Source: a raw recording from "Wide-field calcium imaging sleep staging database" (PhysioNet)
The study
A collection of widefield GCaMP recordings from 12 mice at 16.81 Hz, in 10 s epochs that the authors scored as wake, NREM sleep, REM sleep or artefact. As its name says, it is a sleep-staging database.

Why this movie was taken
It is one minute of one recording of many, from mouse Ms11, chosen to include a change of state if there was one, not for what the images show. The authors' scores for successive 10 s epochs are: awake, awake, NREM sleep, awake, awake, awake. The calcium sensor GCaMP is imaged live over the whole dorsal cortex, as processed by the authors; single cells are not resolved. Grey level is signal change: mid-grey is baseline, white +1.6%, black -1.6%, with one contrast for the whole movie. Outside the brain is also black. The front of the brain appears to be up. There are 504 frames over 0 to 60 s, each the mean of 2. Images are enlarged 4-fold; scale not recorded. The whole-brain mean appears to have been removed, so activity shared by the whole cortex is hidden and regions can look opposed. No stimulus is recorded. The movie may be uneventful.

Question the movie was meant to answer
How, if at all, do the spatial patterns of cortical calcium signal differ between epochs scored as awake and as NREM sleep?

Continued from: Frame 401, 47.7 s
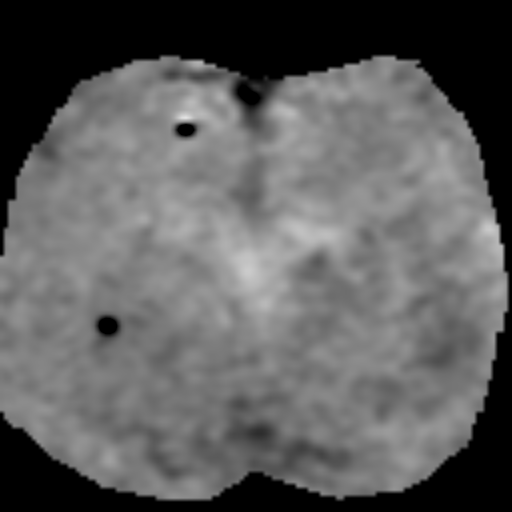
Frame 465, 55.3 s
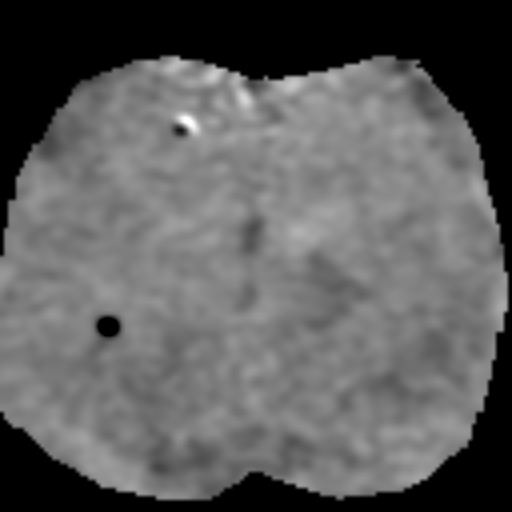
The mouse probably moves again at 51.3 s, and both the cortex and the sagittal sinus change with it. The rim opposite the discs brightens, then at 51.4 s the back edge falls towards the -1.6% limit, most opposite the discs, while both lateral frontal margins brighten; the jump has largely settled by 51.7 s. Somatosensory cortex opposite the discs, darkest laterally near 49.5 s, rises with the jolt to about +0.35% and stays up for about a second, its lateral part peaking near 51.8 s, after the edges have settled. The disc hemisphere rises about half as much. Because this outlasts the jolt and lies away from the sinuses, movement-related firing is plausible, though blood volume or a residual shift could contribute. By 53.2 s the lateral part is dark again, and a medial dark wedge follows by 55.3 s.

The long-lasting central brightness shrinks to a compact midline spot at 49.0 and 50.2 s, then drops below baseline within about half a second of the jolt, leaving a narrow dark strip. The frontal disc also gains a larger bright rim that persists, so a small lasting displacement is likely, perhaps with more absorbing blood in the sinus. Medial cortex beside the strip dips but is bright again on both sides by about 53.5 s, so medial motor firing remains possible apart from the sinus. None of this separates wake from NREM.

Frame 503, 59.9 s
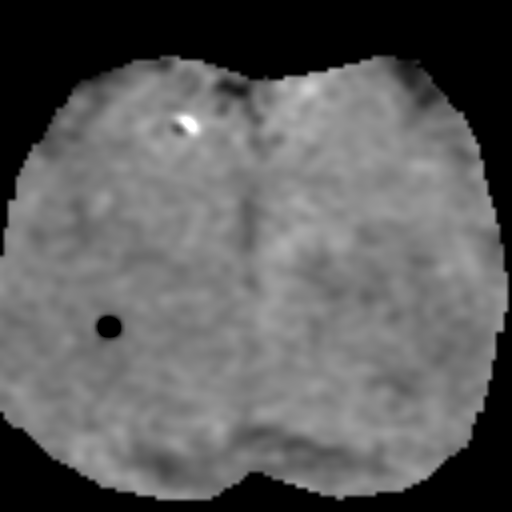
Somatosensory cortex opposite the discs goes through another slow cycle while the mouse is scored awake. Its medial dark wedge fades by 56.9 s, returns more broadly at 57.6 s, adds lateral and posterior patches at 58.3 s, stays broad to 59.2 s and weakens by 59.9 s. The disc hemisphere shows at most a faint partner. Medial, probably motor, cortex opposite the discs is brightest near 58.4 s, when the lateral area is dark. Slow firing that shifts between the two could cause this, but so could local blood volume, and mean removal exaggerates the opposition.

The mouse probably makes one more small movement: at 59.3 s the back edge darkens, at 59.4 s the lateral frontal margin of the disc hemisphere falls towards the -1.6% limit, and by 59.6 s it is bright.

The dark strip over the sagittal sinus is strongest near 56.1 s and weakens slowly without clearing, while its frontal end is darkest near 58.4 s. Changing blood content or small shifts of the brain could explain this, and the frontal disc's shrinking dark core favours some movement.

Across the minute, no regional pattern separates the single NREM epoch from wake; any cortex-wide slow waves would be hidden by mean removal.

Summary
Cortical neurons take up calcium as they fire, so GCaMP reports pooled regional activity. Absorbing blood and brain movement also change the light, and removing the shared mean leaves only differences between regions.

The cortex began near baseline in wake. From 3.2 to about 7.6 s, and more briefly at 11.1 s, tissue over the probable transverse and sagittal sinuses and the lateral frontal margins swung strongly, often to the display limits and often within 0.1 s. Movement of the brain and its vessels, probably as the mouse moved, explains this better than firing. Similar short jolts came at 32.2, 51.4 and 59.4 s.

From about 12 s, somatosensory cortex opposite the discs sank below its surroundings and then fluctuated over seconds. It was darkest and broadest near 13 s in wake, and again broad near 19, 25.6 to 26.8 (NREM) and 34.6 s (wake). The central midline brightened gradually from 12.6 s, through NREM, until the jolt at 51.3 s ended it. With that jolt somatosensory cortex rose for about a second, mainly opposite the discs, the best candidate here for movement-related firing. Slow firing or local blood volume could drive the slower fluctuation.

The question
This movie answers the question only partly, and weakly. Abrupt jolts of the sinuses and margins occurred only in epochs scored awake (3.2 to 7.6, 11.1, 32.2, 51.4 and 59.4 s); the largest step in NREM, at 24.3 s, was small. However, these probably reflect movement, and wake from 33 to 40 s was as still as NREM. The somatosensory dark area was deeper before NREM (13 s) and broader after it (34.6 s) than within it. Central brightness began before NREM and outlasted it, and in another minute from this mouse the central midline was dark, not bright, in NREM. Regional signal between 0.5 and 2 Hz was no larger in NREM than in the neighbouring wake epochs. No regional calcium pattern therefore separates the states here. One NREM epoch is too few, and mean removal would hide cortex-wide slow waves. In a third minute from this mouse, with 30 s of NREM, regional 0.5 to 1 Hz signal rose by roughly a quarter for the first 20 s, so a real difference is not excluded.

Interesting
1. Somatosensory cortex fluctuates over seconds, mainly opposite the discs, in both states, and after 33 s its lateral part tends to sink as medial, probably motor, cortex rises. The same somatosensory region is also dark in wake in another minute from this mouse. This could be slow firing with uneven input to the hemispheres, or local blood volume, and mean removal exaggerates the opposition. I am fairly sure of the recurrence, with swings every 2 to 6 s and no fixed period, but unsure of its source. Traces without mean removal, reflectance imaging and local electrodes in several mice would test it.

2. The probable sinuses may report blood volume as well as movement. The posterior edge darkened modestly between 21.5 and 24.3 s in NREM, stayed dark to 31.5 s and was slightly bright from 33 to 40 s. Mouse cortical blood volume rises in NREM in other work (PMC7758068), but the edge was as dark again late in wake, near 56 s, so confidence is low. Reflectance at a haemoglobin isosbestic wavelength, with motion tracking, over many transitions would test it.

3. After the jolt at 51.4 s somatosensory cortex stayed raised for about a second once the edges had settled. Sensory feedback from movement could drive it, though blood or a residual shift could add. Confidence is low to moderate. Body video and haemoglobin-corrected signals over many movements would test it.

4. The jolt at 32.2 s came about two seconds after the scored return to wake. Body movement may follow cortical arousal, or the 10 s score may misplace waking. Confidence is low. EEG, EMG and face video aligned to the imaging would show the order.

